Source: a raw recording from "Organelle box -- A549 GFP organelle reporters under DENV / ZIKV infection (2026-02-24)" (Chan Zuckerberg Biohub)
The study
Live A549 human lung adenocarcinoma cells, each well carrying one GFP-tagged organelle marker, are imaged in 3D every 6 h on a spinning-disk confocal as two uninfected wells, a dengue-infected well and a Zika-infected well. With this marker there are 17 uninfected fields and 9 for each virus.

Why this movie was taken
It is one uninfected control field (well A2), a baseline for the infected wells. Left panel: GFP-tagged TOMM70, marking the mitochondrial outer membrane; a maximum projection that may not span the whole cell depth, reduced in size, gamma 0.7, fixed contrast, brightest parts may saturate. Right panel: label-free phase of the same field, one plane. Scale 0.352 µm per pixel. Only 4 frames, at 0, 6, 12 and 18 h after the first; filming began a few hours after virus was added to the infected wells. Cells can move, divide or detach unseen between frames. No channel reports infection, and bleaching, drift and focus are uncorrected. Fields of one well may overlap and are not independent replicates. Nobody chose this field for what it shows; it may be uneventful.

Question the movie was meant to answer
Without virus, do the mitochondrial marker's distribution and brightness, and the cells' number and shape, change over 18 h, and if so how?

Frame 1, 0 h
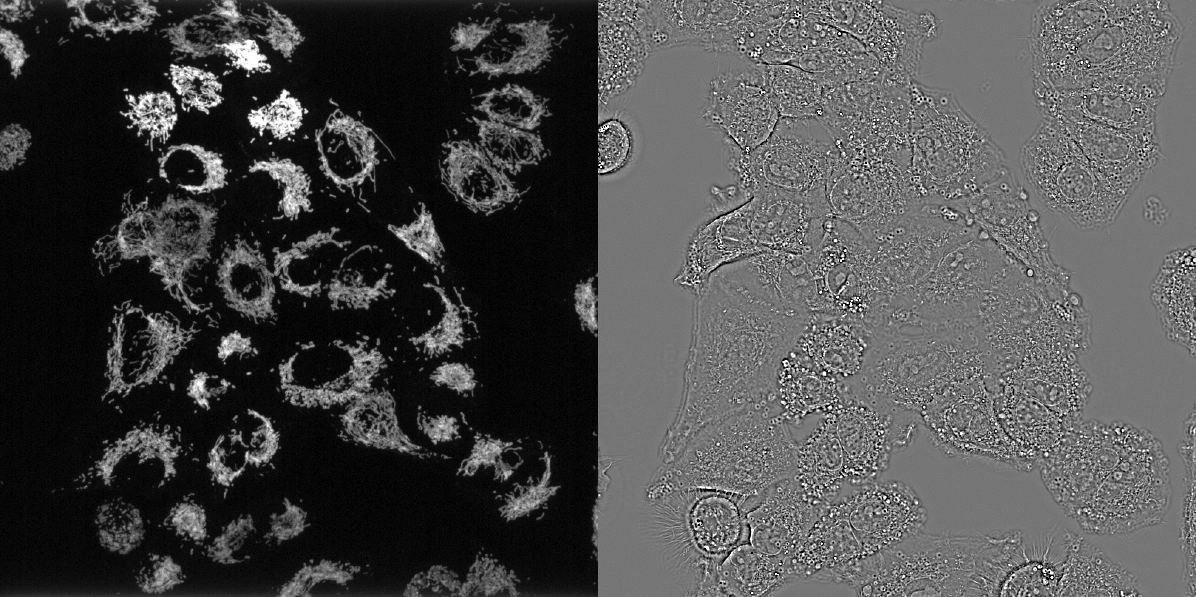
These A549 cells, an alveolar-type lung carcinoma line, are growing as a patchy epithelial island, with GFP-TOMM70 outlining the mitochondria. TOMM70 is an outer-membrane receptor that takes precursor proteins, especially metabolite carriers, from cytosolic chaperones and passes them to the import pore. In other work it also helps relay antiviral signals from MAVS (PMC7583919), one reason to follow it in infection. Mitochondria normally keep fusing, dividing and moving along microtubules, so network shape reflects cell state. This uninfected field asks how far shape, marker level and cell number drift without virus.

At the start most cells look healthy: flat, in contact with neighbours, and granular in phase. Their mitochondria form tubular networks, densest around the dark nucleus as rings or one-sided crescents, with some long filaments reaching outward. Cells differ clearly. Four near the top of the island carry compact, very bright networks, probably from higher marker expression or thicker cell bodies, while others are dim or hold shorter pieces.

Three cells are rounded. Two along the lower edge remain tethered by radiating retraction fibres, and the one at lower left has dim, scattered mitochondria. The third, cut by the left edge of the field, sits apart on open substrate with similarly dim, short pieces. They are probably entering or in mitosis, though without visible chromosomes this is unproven and the isolated one could instead be detaching; part of their depth may also lie outside the projection.

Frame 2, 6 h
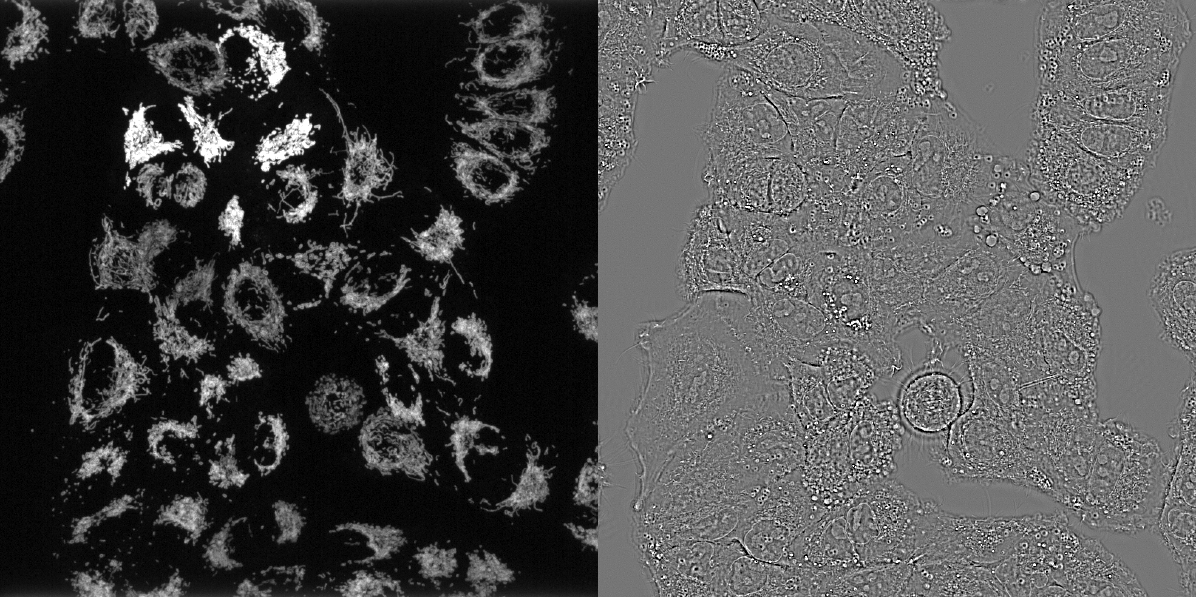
Uninfected cells keep dividing and respreading, and their mitochondria are remodelled along with cell shape. The rounded cells along the lower and left edges are gone, with flat, attached cells in their place, which supports the mitosis guess. A different cell, mid-island, is now round with retraction fibres, its TOMM70 signal dim and dispersed evenly in short pieces. This fits mitotic entry, when, in other work, CDK1-cyclin B drives Drp1-dependent fission so mitochondria can be shared out (PMC7998912). Just below the bright cells, where one cell had a mitochondrial ring around a single nucleus, two small cells now share a rounded outline split by a straight new boundary, each with a compact, dimmer network: probably sisters that have just divided. The upper-right stack of cells keeps the nuclei it had at 0 h.

TOMM70 brightness rises mainly in the four already bright cells near the island's top, whose combined signal is up by at least a third; one of them now holds separate round mitochondria. Cell growth, higher expression, thicker cells or mild stress could explain it. Elsewhere networks remain tubular at similar brightness, so there is no field-wide shift. One left-edge cell has spread a broad lamella, while rounded blebs or vesicles have become more prominent at the right margin, their cause unclear.

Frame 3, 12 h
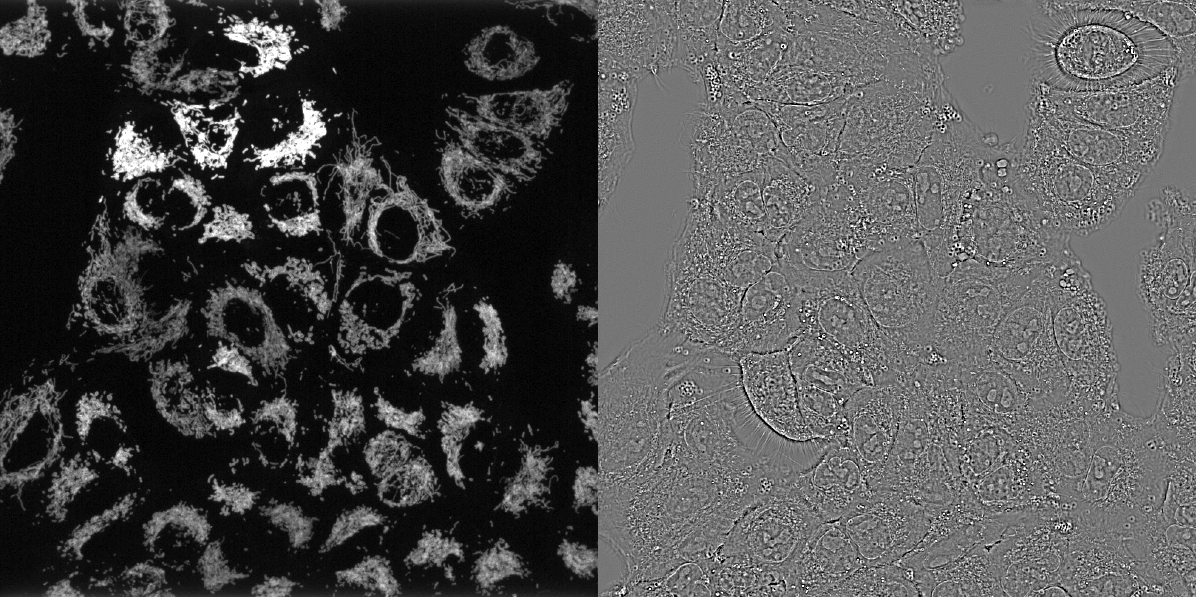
The uninfected island is still growing and closing up, with cells now covering about 85% of the field against about 69% at the start, and its cells keep cycling. The round mid-island cell is gone. Flat cells with compact TOMM70 networks fill its place and the gap beside it, which fits completed division and respreading, though its daughters cannot be identified.

At upper right, another cell has rounded on a halo of retraction fibres. Its mitochondria form a dim ring around a cleared centre, probably a mitotic cell whose spindle region excludes them. A second cell, toward the left, has pulled in one side and left fibres behind. It could be dividing or simply retracting.

Interphase networks stay individual: one cell holds long, fused-looking filaments around its nucleus, while neighbours have shorter pieces. Brightness remains highest in the same four upper cells and has risen a little further, favouring a persistent cell-to-cell difference, probably expression, on top of cell growth. Just below them, the probable sister pair has flattened into two facing crescents, and its signal has recovered to nearly that of the single cell there at 0 h, so this local brightening is better read as respreading after division than as a rise in marker. There is no uniform field-wide rise. The large left-edge cell has shifted outward by roughly 35 µm, and fewer blebs remain at the right margin, so that disturbance did not spread.

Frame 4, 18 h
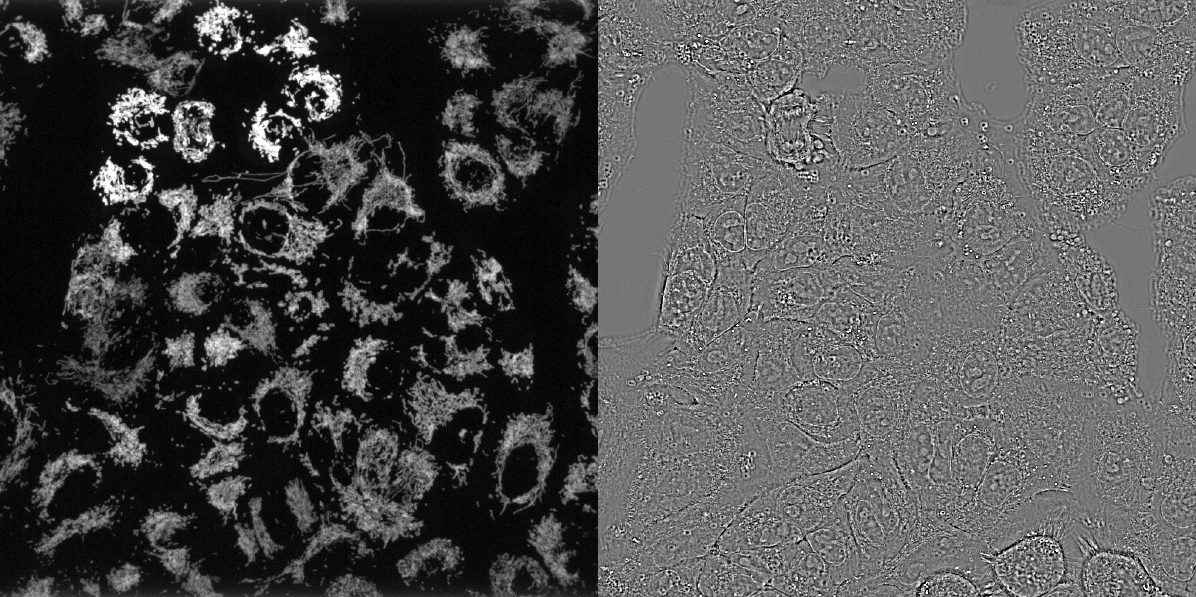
The uninfected cells are still proliferating, and the bright-TOMM70 lineage is dividing too. In the upper group one bright cell is caught in late anaphase or telophase: phase shows two parallel chromosome bands about 12 µm apart, and its mitochondria outline an elongated body with a slight waist, leaving a clear pocket around each band. The cell surface blebs at one pole, as cells elsewhere often do when they divide. The group has grown from four bright cells to seven, counting the dividing one once. Their combined signal rises only slightly, so each carries about 60% of what a bright cell held at 12 h. That is close to what halving at division predicts, so daughters probably inherit high marker levels. This weakens the stress explanation from 6 h and makes arrivals from outside the field less likely.

The upper-right cluster has multiplied as well, from about four nuclei to seven: the rounded cell there has given way to two flat cells side by side, and two of its neighbours have apparently divided. The retracted cell toward the left is also gone, with flat cells in its place. Three rounded cells, two with clear retraction fibres, sit along the lower edge, either entering mitosis or respreading after it.

The gaps have narrowed to about a tenth of the field, and cells look smaller and more crowded. Networks range from long filaments to short pieces, without field-wide fragmentation or brightening. The uninfected baseline therefore drifts through growth, crowding and mitosis, with bright cells becoming more numerous.

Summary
TOMM70 sits in the mitochondrial outer membrane and receives precursor proteins for import. Its GFP tag therefore outlines networks that follow each cell's shape and cell-cycle stage. At 0 h the A549 cells form a patchy island, with mostly tubular mitochondria in rings or crescents around the nuclei, while three rounded cells lie at the lower and left edges. By 6 h these have been replaced by flat cells, a mid-island cell has rounded with dim, short, dispersed mitochondria, and a probable sister pair has appeared below the bright cells. By 12 h the rounded cell too has been replaced by flat neighbours, and an upper-right cell has rounded with mitochondria ringing a cleared centre. At 18 h one bright cell is in late anaphase or telophase, with two separated chromosome bands in phase, the upper-right cluster has grown from about four nuclei to seven, and three cells are round along the lower edge. Proliferation explains the repeated rounding, replacement and closing gaps. Six-hour gaps hide most complete divisions and all fission and fusion dynamics.

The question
Largely answered for this field. Cell number rises from about 49 to about 75 (nuclei and rounded cells counted by eye, edge cells included), while cell cover grows from about 69% to 89% of the field, so mean area per cell falls by roughly 15%. Migration may contribute. Distribution changes with cell state: mitotic-looking cells have dispersed or ring-shaped mitochondria (6, 12 h), while interphase networks stay perinuclear and range from long filaments to short pieces, without field-wide fragmentation. Brightness rises in four upper cells until 12 h, then is shared among seven at 18 h. Typical brightness within the other cells' mitochondria stays within about 5%; total signal rises by about a third mainly because more of the field is occupied. Saturation and uncorrected focus and bleaching limit these figures. Two other uninfected fields, one from this well and one from the second, also filled in and contained rounded cells with steady typical brightness, but the bright group supplies 21–27% of the signal here, a larger share than very bright cells supply there (6–19%), so this field is not typical in that respect.

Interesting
1. Very bright TOMM70 cells stay clustered and go from four to seven between 12 and 18 h, each with about 60% of the earlier signal per cell. Signal accumulated during growth and then divided between daughters of a high-expressing clone is likely (moderate to high confidence), although excess receptor might itself alter mitochondria, since some of these cells held separate round ones at 6 and 18 h. Track lineages every 10 minutes, and compare sorted bright and dim cells for total TOMM70, membrane potential and import.

2. Unusually long mitochondrial filaments recur in cells right of the bright group in every frame, and at 18 h some extend far from the nucleus. A persistent pro-fusion state, or stretching along microtubules, could explain this (low to moderate confidence). Test with photoactivated matrix GFP, microtubule labelling and Drp1 or mitofusin staining.

3. Several central cells are packed with refractile granules in phase at 0 and 6 h, but the island looks smoother by 12–18 h; the strongly granular fraction of cell area falls from about 18% to 11%. It also fell in the other field of this well (19% to 10%) but less in the second well (17% to 15%). Lipid droplets or vesicles may be consumed or diluted by division, or compact cells may simply thin as they spread into the sheet (low confidence, because a single focal plane could mislead). A549 cells do hold lipid droplets, which in long quiescent culture mature into multilamellar bodies (PMC5085087). Test with lipid-droplet and lysosome dyes in z-stacks, with and without lipase inhibition.

